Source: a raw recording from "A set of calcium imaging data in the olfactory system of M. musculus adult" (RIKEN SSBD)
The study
Two-photon GCaMP imaging in living adult mice of olfactory sensory neurons and of mitral/tufted cell dendrites in olfactory bulb glomeruli, under controlled nasal airflow and odor. The collection varies airflow rate, odor, dilution, and periodic versus continuous airflow; each movie is one trial.

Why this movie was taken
It is one trial with guaiacol 1:1000 (inferred from the file label) and periodic airflow, one artificial sniff per 0.6 s (inferred). Signal is attributed to mitral/tufted dendrites in glomeruli (inferred); GCaMP variant and mouse genotype are not given. Both panels show the same 509 x 24 µm strip, 0.66 µm per pixel. Top: fluorescence, gray. Bottom: dF/F against the 47-52 s mean: black no change, red +30%, yellow +80%, white +150% or more (clipped), blue -25%, cyan -50%. The 207 frames, 0.106 s apart (each the mean of 3 scans, about 6 per sniff), cover 47.0-68.8 s of a 76 s recording. Odor onset, about 54 s, is inferred from other signals in the series, not recorded. The image is smoothed, detector offset is not subtracted, and motion and bleaching are uncorrected.

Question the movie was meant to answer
Does calcium signal along the strip vary with the sniff cycle, and does it change, where and when, around the inferred odor time?

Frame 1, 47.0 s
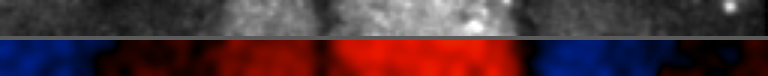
Mitral and tufted cells each send an apical dendritic tuft into one glomerulus, where axons of sensory neurons sharing one odorant receptor excite it with glutamate and local interneurons inhibit it. GCaMP in these tufts probably reports calcium entering through synaptic receptors and voltage-gated channels, so each glomerulus reads out one receptor channel. In other work, airflow alone can drive sensory neurons, many of which are mechanosensitive, so tufts can follow sniffing without odor. This trial asks whether they follow the 0.6 s artificial sniff, and how guaiacol, expected near 54 s, alters that.

The strip crosses what look like several glomeruli: a bright one about 125 µm wide, a smaller one beside it across a narrow dark gap, and dimmer neuropil on either side. Resting brightness mixes GCaMP expression with baseline calcium, so it does not rank activity.

Well before the inferred odor, the bright glomerulus sits roughly 30% or more above its 47–52 s mean and its smaller neighbour is more modestly raised, while the dim neuropil beyond them is partly below its own mean. The tufts are therefore not all in the same state. They may occupy different sniff phases, with some excited while others are inhibited or recovering, but a single frame cannot separate this from slow drift, bleaching or movement.

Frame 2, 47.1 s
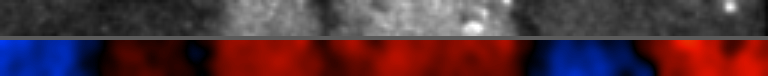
Tufts at different points along the strip are changing in opposite directions within one sixth of a sniff. The neuropil at the end beyond the bright glomerulus climbs from near its own mean to about 25–35% above it, while the bright glomerulus eases from roughly 30% to nearer 20%. Its smaller neighbour edges up, and the patch between the bright glomerulus and the rising neuropil stays below its mean. The sharp border between that low patch and the rising one suggests two glomeruli receiving different receptor channels.

A rise this fast fits a burst of synaptic and voltage-gated calcium entry, and the partial fall fits slower calcium clearance and unbinding from GCaMP. Bleaching or slow drift cannot explain the rise, so the staggered-sniff-phase idea gains some support. Still, a single step in dim tissue could be noise or local movement, and only repetition every 0.6 s would establish sniff coupling.

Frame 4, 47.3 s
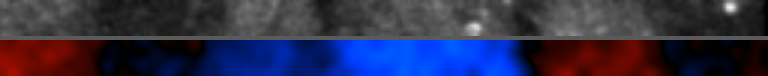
The tufts in the bright glomerulus are emptying of calcium quickly while others fill. Over about 0.2 s this glomerulus falls from roughly 20% above its mean to some 30% below. Its smaller neighbour falls later and less far, and the neuropil at the strip's far end returns near its mean. The low patch between that end and the bright glomerulus climbs to perhaps 15–20% above its mean, as does the neuropil at the opposite end.

A fall this steep needs excitation to stop and a fast indicator; feedback inhibition may help end it. Because the reference averages several sniffs, "below mean" may simply be the trough between sniffs, not suppression below rest. Discrete bright spots stay in place, and the opposing changes argue against a shared focus shift. Staggered phases look likelier, though no full cycle has repeated yet.

The once-dim patch now stands out as a probable glomerulus, so part of the brightness contrast noted earlier was momentary activity.

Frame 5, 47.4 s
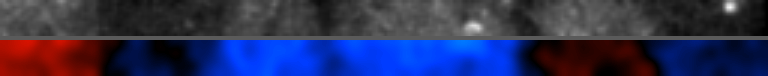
The smaller glomerulus has now emptied of calcium, slightly after its bright neighbour and to a similar depth, about 25% below its mean. The bright glomerulus itself has stopped falling, so its tufts have probably reached the trough between bursts, where extrusion and weak residual entry balance. The lag is no longer than one 0.1 s step and could be shorter, but it suggests that the two tufts receive input or inhibition at different times. In other work, sniff-phase lags arise from differences in receptor-neuron latency, local inhibition, and the mix of mitral and tufted cells; this movie cannot choose among them.

Elsewhere, the recently raised patch is already fading toward its mean and the dim neuropil beyond it slips nearly 10% below, while the opposite end climbs a little further, to nearly 20% above. Excitation thus peaks at successive times in different places, which favours staggered phases over a shared brightness or focus change. Only about two thirds of a sniff has passed, so repetition remains untested.

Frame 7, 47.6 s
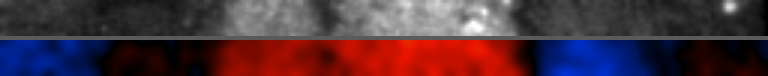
The tufts in the bright glomerulus have been excited again, completing the first visible cycle. Their calcium signal climbs from about 25% below its mean to roughly 20% above within about 0.1 s, then rises more slowly to just over 25%, so fast synaptic and voltage-gated entry probably outruns clearance before nearing its peak. The smaller glomerulus follows, no more than 0.1 s later, reaching about 20% above its mean. Because it also lagged on the way down, its whole cycle seems shifted, which fits later input better than inhibition merely ending its burst late.

The tufts on either side of this pair move the opposite way, falling to 10–15% below their means, while the far-end neuropil begins to rise. This pattern closely matches the movie's start, 0.6 s earlier, as sniff coupling predicts. It precedes the inferred odor, so airflow-driven receptor input is the likely source. One repeat is not proof, and breathing-linked movement could contribute, though fixed landmarks stay in place.

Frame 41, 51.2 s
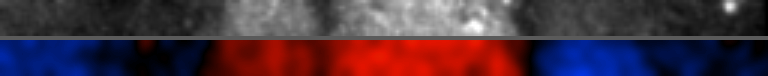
The tufts are still following a 0.6 s rhythm. Six sniff periods on, each glomerulus has returned to nearly the same state, which makes sniff coupling much more convincing, although no airflow trace confirms it. In the latest cycle the bright glomerulus falls from about 30% above its mean to 25–30% below over roughly 0.3–0.4 s, then recovers mostly in one 0.1 s step, as expected if synchronous receptor input loads calcium faster than it clears. Its smaller neighbour trails in every cycle, in both rise and fall, by roughly 0.06 s, about a tenth of a sniff, and the flanking patches again peak while this pair is in its trough.

Peaks and troughs have not visibly drifted, so bleaching and adaptation are minor so far. The neuropil beside the smaller glomerulus moves only about 5% either way and the isolated far-end spot stays steady, which argues against movement of the whole field. The far-end neuropil still crests once per sniff, but at only about 5–12%, so its large early rise was an unusually strong cycle of a weak rhythm. This is still the pre-odor baseline, probably driven by airflow.

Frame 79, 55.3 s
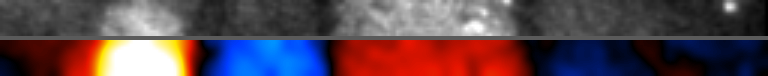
Guaiacol has probably reached the nose, and the tufts have split into excited and suppressed groups within one sniff. The neuropil beside the smaller glomerulus, which barely modulated before, lights up from about 15% to 135% above baseline in a single 0.1 s step at 54.6 s. It is a discrete glomerulus about 60 µm wide, presumably receiving guaiacol-sensitive receptor axons. Its calcium falls only to about 80% between the first two sniffs and exceeds 170% at each peak, so drive recurs faster than calcium clears. It rises slightly less than 0.1 s before the bright glomerulus, suggesting earlier or stronger input.

The bright glomerulus still follows the sniff, but its range has shifted from about ±30% to roughly −5% to +50%, consistent with added excitation. Its smaller neighbour loses its very next peak, cycling from about −7% to −32% and still lagging. Lateral inhibition through interneurons is plausible, but in other work suppressed tufts usually also receive less glutamate (PMC8059884), so weaker receptor input is at least as likely.

These opposite shifts rule out a uniform focus or brightness change, and they fit the inferred odor time.

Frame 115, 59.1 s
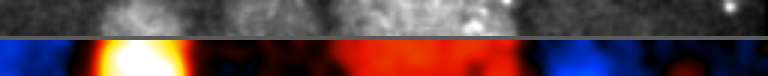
Roughly six sniffs on, the tufts keep their odor pattern, so guaiacol is probably still arriving, but the excitation it evokes is slowly waning. The guaiacol-responsive glomerulus still sinks only to about 60–80% between sniffs. Its peaks, clipped in the ratio but readable in the fluorescence, slip from about 190% to 170%, which suggests mild receptor-neuron adaptation or synaptic depression. It turns upward while the bright glomerulus is still falling, so its lead, about a tenth of a sniff on average, persists.

The smaller glomerulus now peaks near its mean instead of slightly below, while its trough remains near −30%. Its peak is still below the pre-odor 20%, so suppression mainly trims its excitation and has eased only slightly. Weaker lateral inhibition or slowly returning receptor input could explain this. The bright glomerulus now peaks near 35% rather than 47%, while its trough has stayed near −15% to −20% since the second odor sniff. Its sniff-locked burst is therefore what shrinks, which again fits adapting input.

The patch on the far side of the bright glomerulus keeps its opposite phase with smaller crests than before odor, mostly 4–7%, so the odor also reduces its drive.

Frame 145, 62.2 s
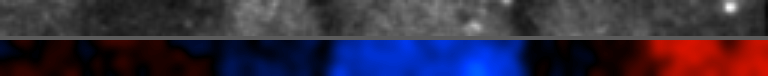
Guaiacol drive has probably collapsed, and three glomeruli change together between the sniffs at 60.2 and 60.8 s, which fits odor removal better than gradual adaptation, though its time is not recorded. The guaiacol-responsive glomerulus drops from peaks near 170% to about 115%, then 80%, then about 27%, and finally sinks near its mean.

The smaller glomerulus regains its full peak, about 25%, in that first sniff, while its responsive neighbour still peaks at two thirds of its odor level. Inhibition that simply tracked the neighbour's output should have lifted more gradually, so the return of its own receptor input is a better fit, although interneurons driven from elsewhere remain possible.

The bright glomerulus still troughs near −30%, but its peak falls from about 30% to 14% in the same sniff and then to about 10%, below its pre-odor 27%. Receptor-neuron adaptation, synaptic depression or lingering inhibition could weaken its airflow-driven burst. General bleaching fits poorly with its neighbour's recovery. A small bright body at its edge dims more than the surrounding neuropil, so a local focus shift remains possible.

The far-end neuropil rises in that sniff too and stays about 20–27% raised around 62 s, possibly a post-odor response, though local movement remains possible in this dim tissue.

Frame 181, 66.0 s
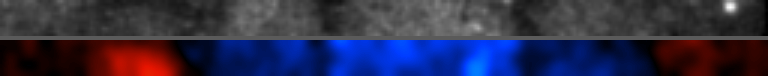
Six sniffs on, the tufts have settled into an airflow-like rhythm, but the guaiacol aftermath has not simply cleared. The guaiacol-responsive glomerulus first fell nearly silent, its sniff peaks fading from about 15% to 5% by 63.7 s, and has since regained them, reaching about 20% at 66.0 s and more at its core. It again turns upward before its neighbours do. Odor that only washes away should not produce this regrowth, so receptor neurons recovering from adaptation, with or without some residual guaiacol, are more plausible.

The smaller glomerulus is back to its pre-odor range, about −24% to +20%, and the flanking patches again fill while the pair empties, so its suppression has ended.

The bright glomerulus is both lowered and weakened: it swings about 42 points, from −35% to +7%, against nearly 60 before odor. Its steepest loading, just under 30 points in 0.1 s instead of about 40, has shrunk in proportion, as expected for a smaller synchronous burst. Lasting inhibition or receptor-neuron adaptation could cause this; a local focus shift remains possible. The far-end neuropil, still cresting near 30% at 64 s, is subsiding to crests of about 15%.

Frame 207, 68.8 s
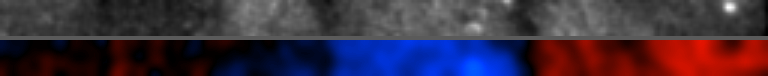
The tufts finish close to their pre-odor, airflow-like rhythm, with guaiacol's aftermath persisting mainly in its responsive glomerulus. That glomerulus now rises from near its mean to about 25% each sniff, more than 30% at its core, starting while the bright glomerulus is still in its trough. Its weak ripple before odor kept time with the smaller glomerulus, whereas this rhythm has the early timing it showed during odor. It is also centred in the guaiacol-responsive area, strongest on the side away from the smaller glomerulus. A return of its own receptor input therefore fits better than a stronger version of the earlier ripple; residual guaiacol or new airflow sensitivity could supply it.

The bright glomerulus still loads calcium abruptly, about 30 points in 0.1 s, and swings from roughly −34% to +14%. Its lowered peaks have only partly recovered. Its smaller neighbour keeps its normal range, but now starts to rise only about 0.02 s after the bright glomerulus instead of 0.05 s, so their input timing has not fully returned.

The far-end neuropil is no longer steadily raised: it stays about 5% below its mean through one whole sniff, then reaches about 25% in the last. Its isolated spot changes little, so intermittent excitation resembling the 47.1 s burst is plausible, though movement remains possible.

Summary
Each glomerulus pools axons carrying one odorant receptor onto mitral/tufted tufts, while interneurons inhibit those tufts. From 47 to 54 s, probably under airflow alone, the bright glomerulus swings about ±30% every 0.6 s. Its smaller neighbour lags by roughly 0.06 s, and the flanking patches fill while this pair empties. Calcium loads abruptly and clears more slowly, as expected if receptor axons fire in synchronous bursts.

At 54.5–54.6 s, guaiacol probably takes effect. A nearly silent glomerulus jumps to above 130% within two 0.1 s steps, then cycles from roughly 55–95% to 170–190% for ten sniffs, its peaks slipping by about a tenth. Meanwhile the bright glomerulus shifts upward, though its peaks wane from 49% to 31%, and the smaller one loses its excitatory peaks. Between the sniffs at 60.2 and 60.8 s the state switches, probably because odor is withdrawn: the responsive glomerulus drops to a peak near 115% and then decays over several sniffs, the smaller one regains its full peak at once, and the bright one's peak halves.

The bright glomerulus then follows the sniff over a lower and smaller range, about −34% to +14% at the end. The responsive glomerulus becomes nearly quiet around 63–64 s, then its rhythm grows again until the end.

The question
Calcium varies with the sniff: the movie shows this clearly in most glomeruli. The 47.0, 47.4 and 51.2 s frames show peak, trough and a matching peak seven periods after the first, and the 0.6 s rhythm continues throughout. Without an airflow or breathing trace, the coupling is inferred from period alone.

Calcium also changes around the odor time, and clearly by place: one glomerulus is strongly excited from 54.5 to about 61.4 s, one neighbour is raised, and another is suppressed (55.3 and 59.1 s). A second guaiacol trial repeats these changes on the same sniffs. Attribution to guaiacol is still only partly established, because onset was not recorded and neither trial is a blank.

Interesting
1. The responsive glomerulus regains sniff-locked peaks, from about 5% near 63.7 s to about 25% by 68 s, with the early timing it had during odor; the second trial does the same. Steadily clearing odor alone should not produce growth. Receptor neurons recovering from adaptation, perhaps with residual guaiacol, or newly sensitized to airflow, could. Confidence: regrowth high, cause low. Test with longer recordings, blank trials and simultaneous receptor-axon imaging.

2. Adjacent glomeruli keep different sniff phases. Over many cycles the responsive glomerulus leads the bright one by about 0.06 s during odor, and the smaller one's rise lag shrinks from 0.05 to 0.02 s afterwards. Timing might help label receptor channels. Confidence: high for the order during odor, moderate for the later change, since these lags are shorter than a frame and appear only in pooled cycles. Test with faster scans, varied sniff rates, and cell-type-specific GCaMP to separate mitral from tufted cells.

3. The smaller glomerulus loses mainly its peaks during odor and recovers in a single sniff at 60.8 s, while its responsive neighbour still peaks at two thirds of its odor level and the bright one stays lowered. That timing disfavours inhibition that simply follows the neighbour's output. In other work suppressed tufts usually receive less glutamate (PMC8059884), so reduced receptor input is a strong alternative; adaptation could explain the bright one. Confidence: high for the difference, low for mechanism; a local focus shift in the bright glomerulus remains possible. Test with receptor-axon imaging, local GABA-receptor block and a calcium-insensitive reference dye.

